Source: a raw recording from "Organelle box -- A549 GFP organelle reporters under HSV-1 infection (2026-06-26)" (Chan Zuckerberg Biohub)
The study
Live human A549 lung adenocarcinoma cells, each well carrying one GFP-tagged organelle marker, were filmed uninfected or infected with mCherry-tagged herpes simplex virus 1 (HSV-1) at MOI 3. For this marker there are 9 uninfected fields (well A4) and 32 infected fields (wells B4, C4).

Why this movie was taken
It is one uninfected control field, well A4, for comparison with the infected wells. Top left: GFP-tagged ACTB, marking the actin cytoskeleton (maximum projection, which may not span the cells' whole depth). Top right: label-free phase reconstructed from brightfield, one plane. Bottom left: the channel for the virus's mCherry, which fills infected cells, one plane. Bottom right: Hoechst (DNA), one plane. Seven frames, at 0, 3, 6, 9, 12, 15 and 18 h after virus was added to the infected wells; 0.352 µm per pixel; spinning-disk confocal. Contrast is fixed, with gamma 0.7 on fluorescence, and the brightest parts can saturate. Bleaching, drift and focus are not corrected. Cells can move, divide or detach unseen between frames. Fields of one well may overlap and are not independent replicates. The movie was not chosen for what it shows.

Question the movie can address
Without virus, what happens over 18 h to the cells' shape, number and position, the ACTB signal and the nuclei, if anything?

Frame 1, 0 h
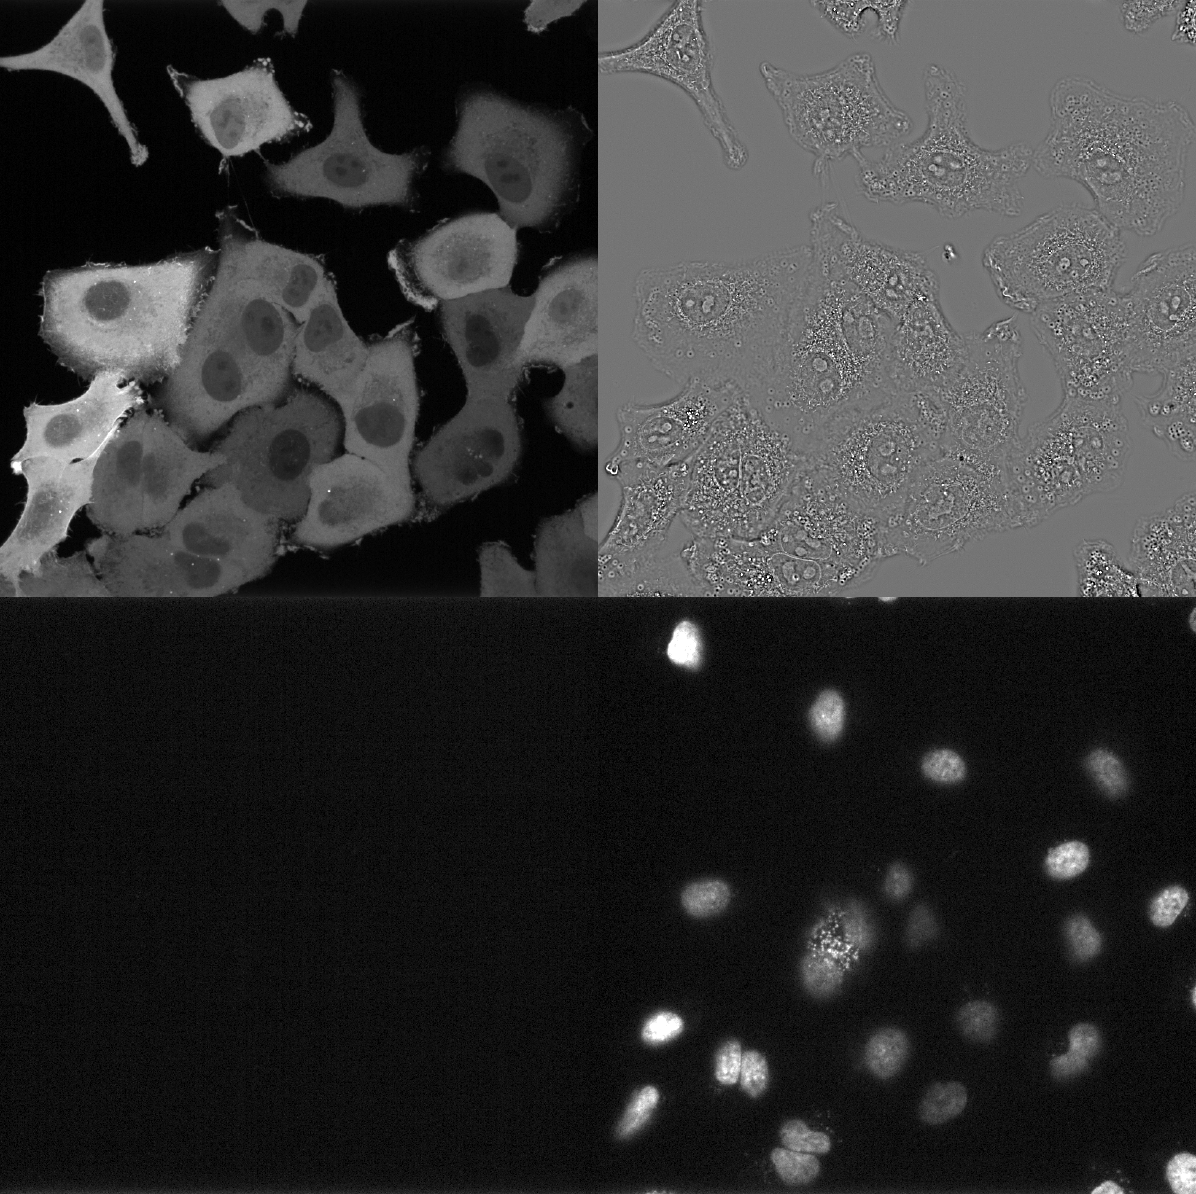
These A549 cells are lung epithelial tumour cells that crawl, adhere to neighbours and divide. Their β-actin cycles between soluble monomer and filaments: assembly at free margins drives protrusions, while myosin pulling on filaments shapes and retracts the cell body. GFP-ACTB reports both pools, so diffuse signal is probably largely monomer and fine unresolved filaments. This uninfected well sets the baseline of motility, growth and actin change against which HSV-1 effects can be judged.

At 0 h the cells are spread and subconfluent, with a cohesive island surrounded by looser cells and open substrate. ACTB fills the cytoplasm, is lower in nuclei, and concentrates in ruffles and fine spikes at free edges; one cell bordering the gap carries a broad ruffled margin, suggesting active protrusion. Another cell is drawn out into long, thin processes. Few thick stress fibres are evident. Brightness differs severalfold between neighbours, probably reflecting tagged-actin expression more than filament content.

The roughly twenty nuclei look interphase, with smooth outlines and nucleoli visible in phase, and no obvious mitotic figures. Several cells appear binucleate or have lobed nuclei. Hoechst puncta clustered beside one nuclear pair may be stained vesicles or debris. The viral channel is blank, as expected without virus.

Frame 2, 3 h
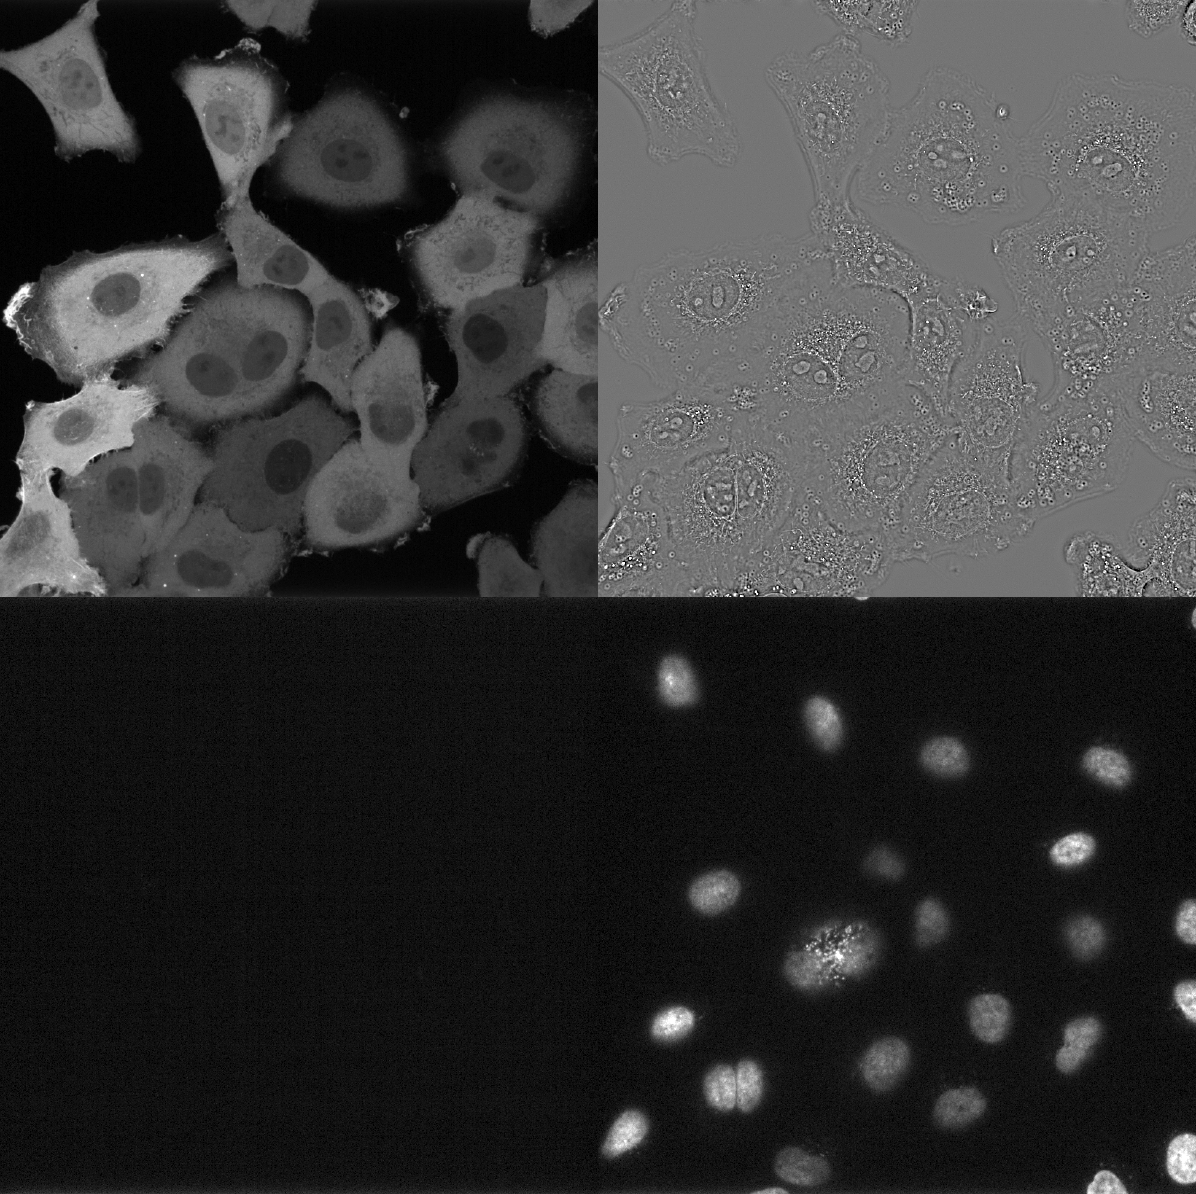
The cells stay motile, mainly reshaping over these 3 h rather than travelling far. The cell with long processes has drawn them in and spread; its less intense, broader nucleus is probably flattening or changing focus with the body, not losing DNA. A neighbouring loose cell has also lost its spiky arms, while another now tapers to a contact with the island. These changes fit actin-driven spreading balanced by myosin-driven retraction.

Protrusion is transient: the gap-bordering cell lost most of its broad ruffle with little nuclear displacement, whereas the bright cell at the island's edge built an ACTB-rich ruffle on its outer side and narrowed opposite, suggesting new polarity.

The Hoechst puncta stayed with the central binucleate cell as its nuclei rotated, favouring vesicles over loose debris. The lower nuclear pair has separated, one nearly leaving the field, so those were probably two cells. No mitosis or death is evident, and the viral channel remains blank.

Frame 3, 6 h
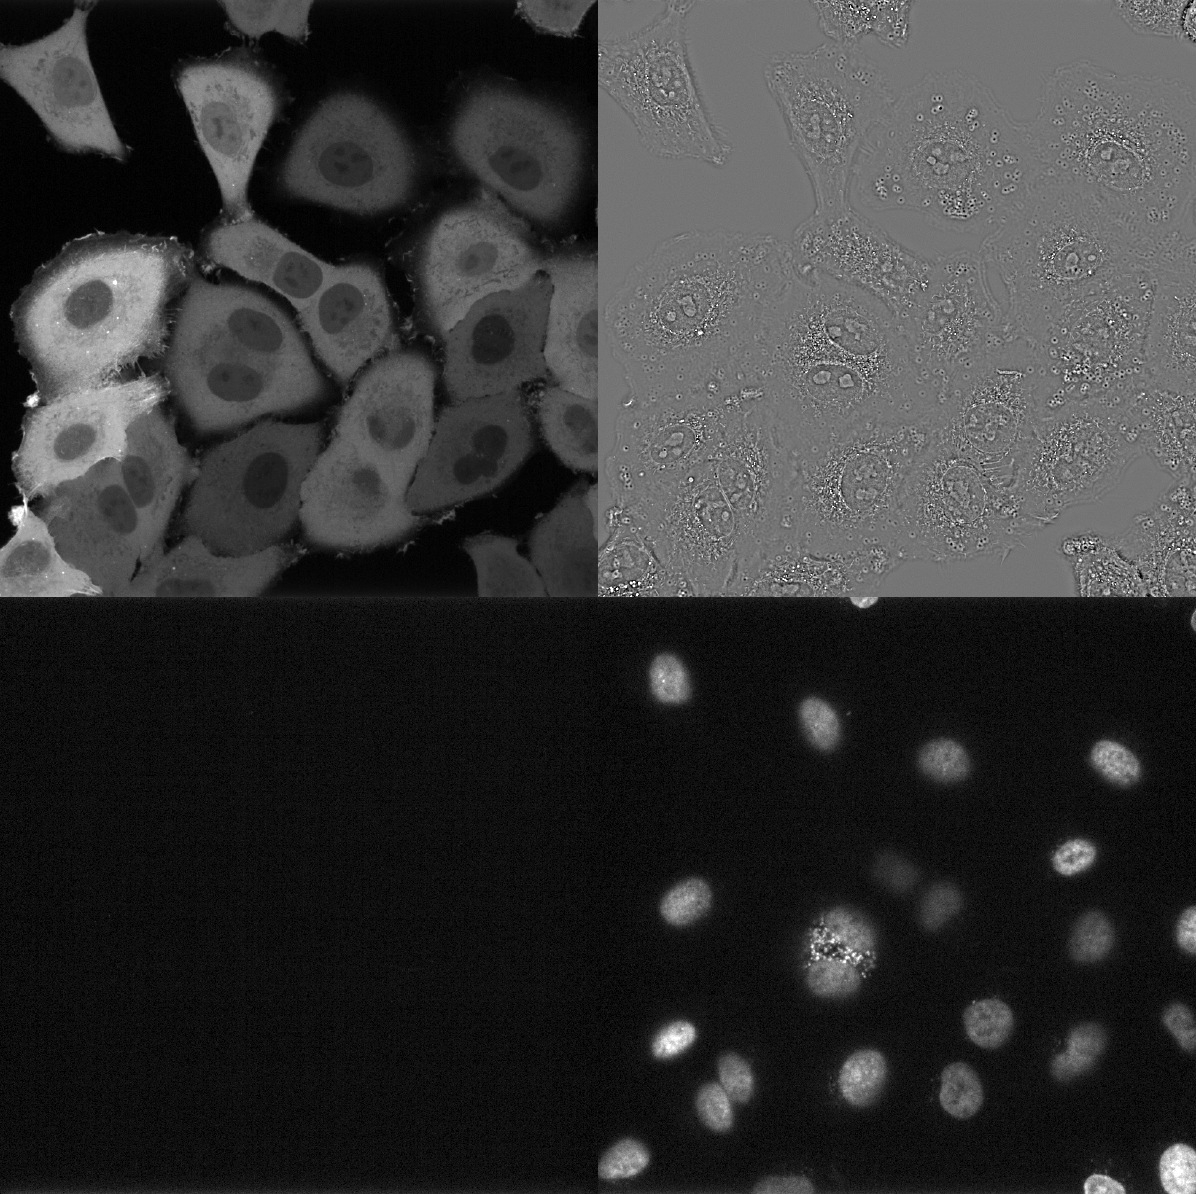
The cells keep switching between polarised and broadly spread shapes, so polarity here lasts only hours. The bright cell at the island's edge moved its nucleus about 11 µm outward, the way its ruffle pointed at 3 h, then lost that large ruffle and withdrew its opposite taper. It now has a thin lamella with small ruffles along the free margin and fine spikes facing its neighbour, probably retraction fibres or filopodia. Its earlier polarity thus yielded a short advance before protrusion spread around the edge. The corner cell below has drawn in to a thin process, while the paired cells by the gap have shortened and broadened.

The central binucleate cell's nuclei swung around each other again, and the Hoechst puncta stayed gathered between them. This supports stained perinuclear vesicles, perhaps lysosomes, carried with the nuclei. Probably cytoskeletal forces turn the whole complex.

Cell number changes only through cells crossing the field edge. Nuclei remain interphase, the lobed one included, ACTB shows no collective shift, and the viral channel stays blank.

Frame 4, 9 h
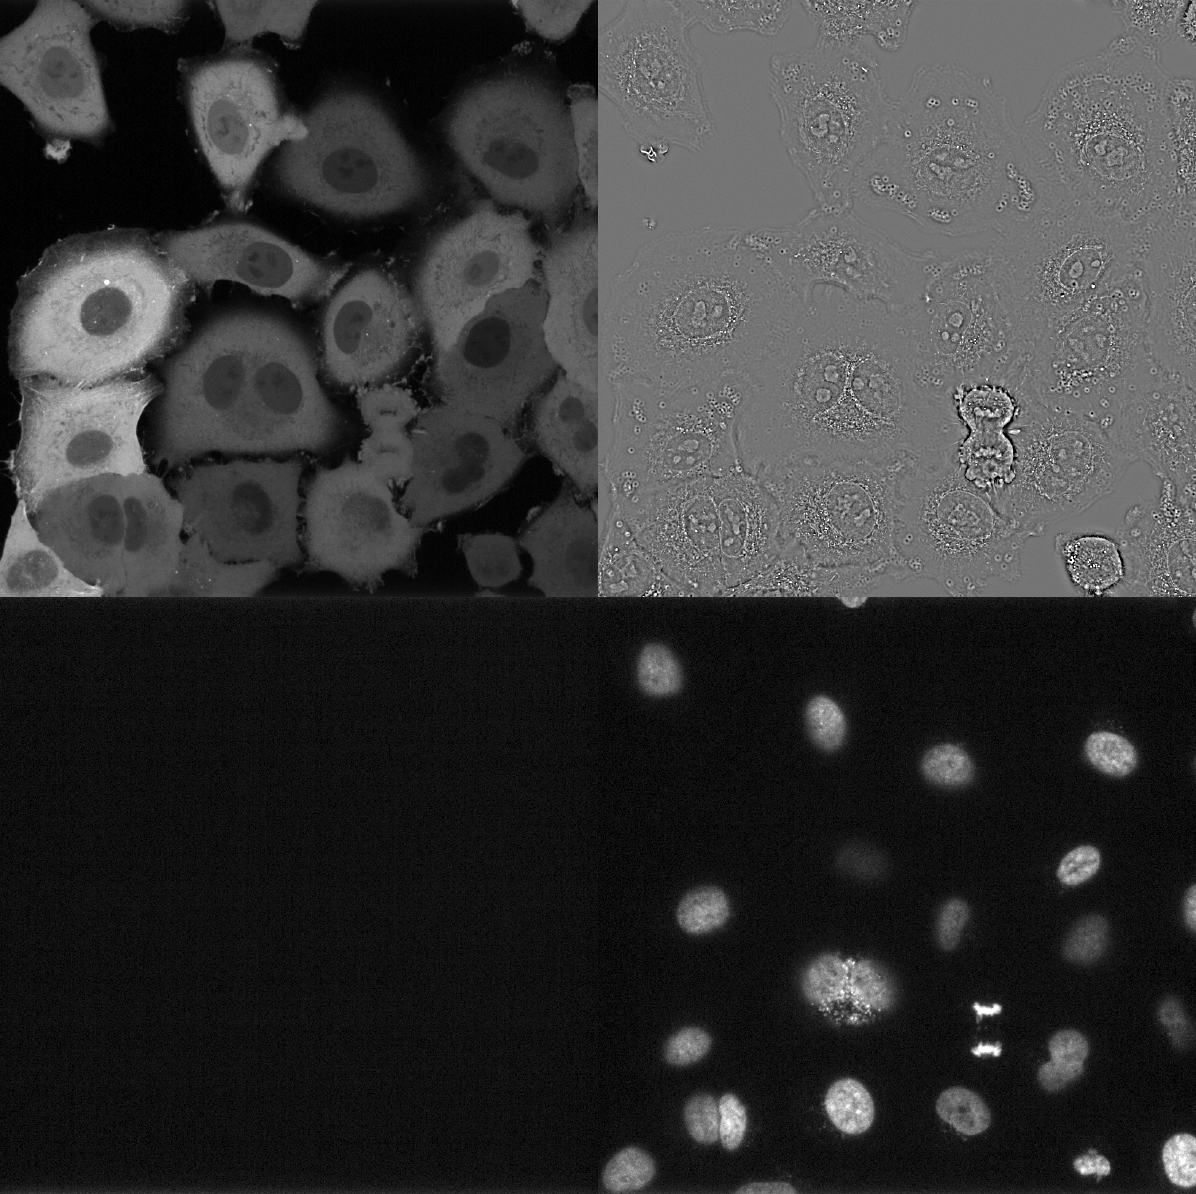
Proliferation is now visible: the cell right of the central binucleate cell has gone from spread interphase to late anaphase within 3 h. It has rounded up, its condensed chromatids form two parallel plates about 12 µm apart, and a furrow pinches it into a dumbbell. Spindle microtubules probably separated the chromatids, while actin and myosin tighten a contractile ring midway between them. ACTB outlines both lobes but no ring stands out, perhaps because the projection misses part of this tall cell. Another cell, near the lower margin, has rounded, with compact, irregular chromatin. That fits prometaphase, though early death is not excluded. In an uninfected well, rounding alone is therefore not viral damage.

Elsewhere, the paired cells by the gap have parted; one stretches toward the bright island-edge cell, opening a space above the binucleate cell. That cell's nuclei now lie side by side, puncta still packed against them, and both stay interphase. The viral channel stays blank.

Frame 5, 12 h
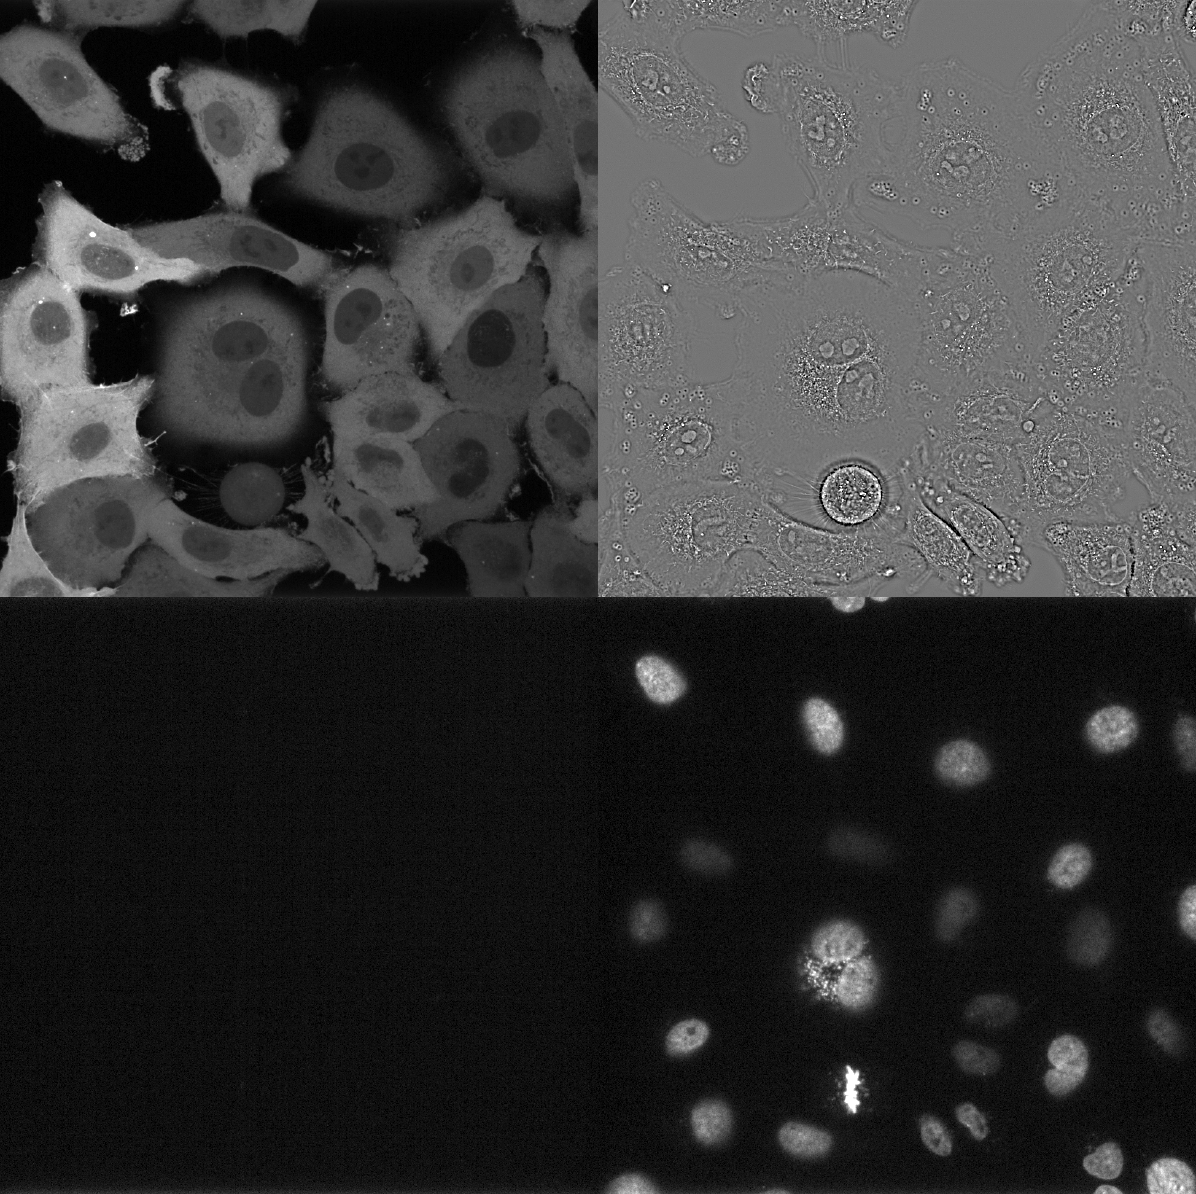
Division now dominates the field. The anaphase cell has finished: its two daughters lie side by side, respread, with decondensed nuclei. The bright island-edge cell has been replaced by two smaller, equally ACTB-bright cells, and the cell below the anaphase pair by two narrow cells with small nuclei, so both probably divided unseen. The rounded cell near the lower margin has respread around a small nucleus, with another at the field edge, which favours mitosis over death.

The cell below the central binucleate one has entered metaphase. It is a sphere whose chromosomes form an edge-on plate, still tethered by ACTB-containing retraction fibres. These mark its former adhesions and, in other cultured cells, help orient the spindle (PMC7614879); here most extend to either side of the plate, roughly along the expected spindle axis.

One of the paired lower-left cells has moved about 26 µm alongside it, probably using the space it vacated. The binucleate cell's nuclei turned again without dividing. The viral channel stays blank, so this rounding and respreading is normal growth.

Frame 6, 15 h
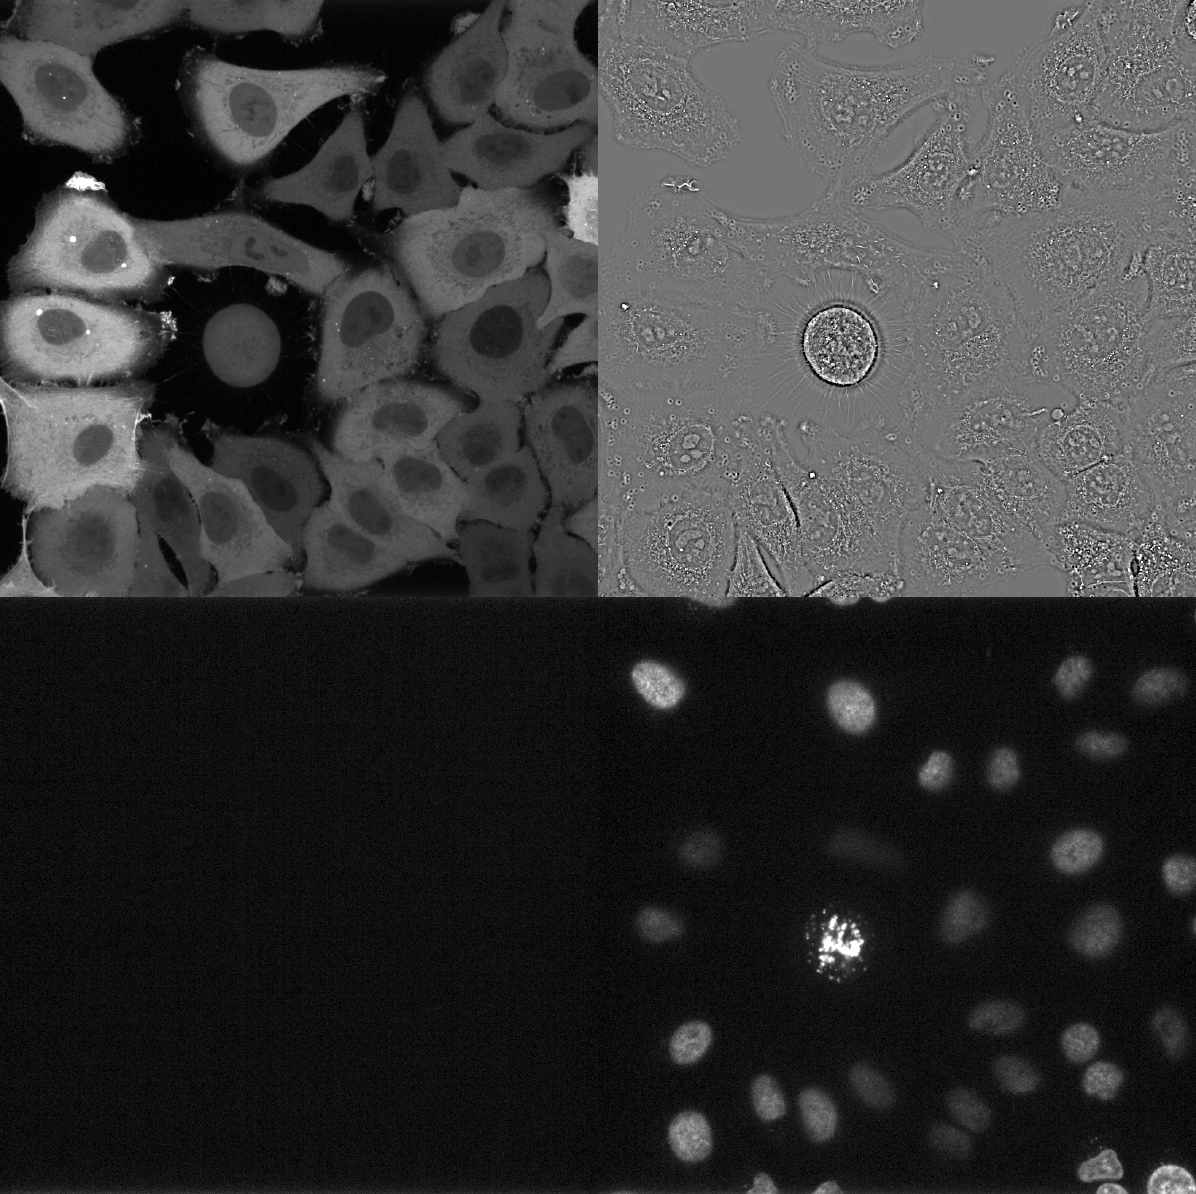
The central binucleate cell has entered mitosis, probably as prometaphase: it is a sphere about 27 µm across, ringed by retraction fibres, with condensed chromatin scattered in one shared mass instead of a plate. ACTB now fills the area its nuclei had excluded, consistent with breakdown of both envelopes. Their shared cytoplasm probably synchronised them; the scattered Hoechst puncta may include the old vesicles.

The metaphase cell has been replaced by two dim, respread cells whose nuclei lie about 36 µm apart, along the predicted spindle axis, with a brighter neighbour wedged between. Two small cells occupy the lobed-nucleus cell's place, so that nucleus evidently did not block division. The broad cell above the island also became a pair, and its upper-right neighbour probably did too.

In the stretched cell above the sphere, ACTB exclusion from the nucleus, already slightly weaker at 12 h, has almost gone, leaving dark nucleolus-like patches. Its Hoechst stays dim and diffuse, which speaks against early mitosis. The nucleus has been broadening and the surrounding ACTB was dimmer by 12 h, so a thinned cell whose nucleus is projected with overlying cytoplasm, or a leak through a transient envelope rupture, could explain this. The viral channel remains blank.

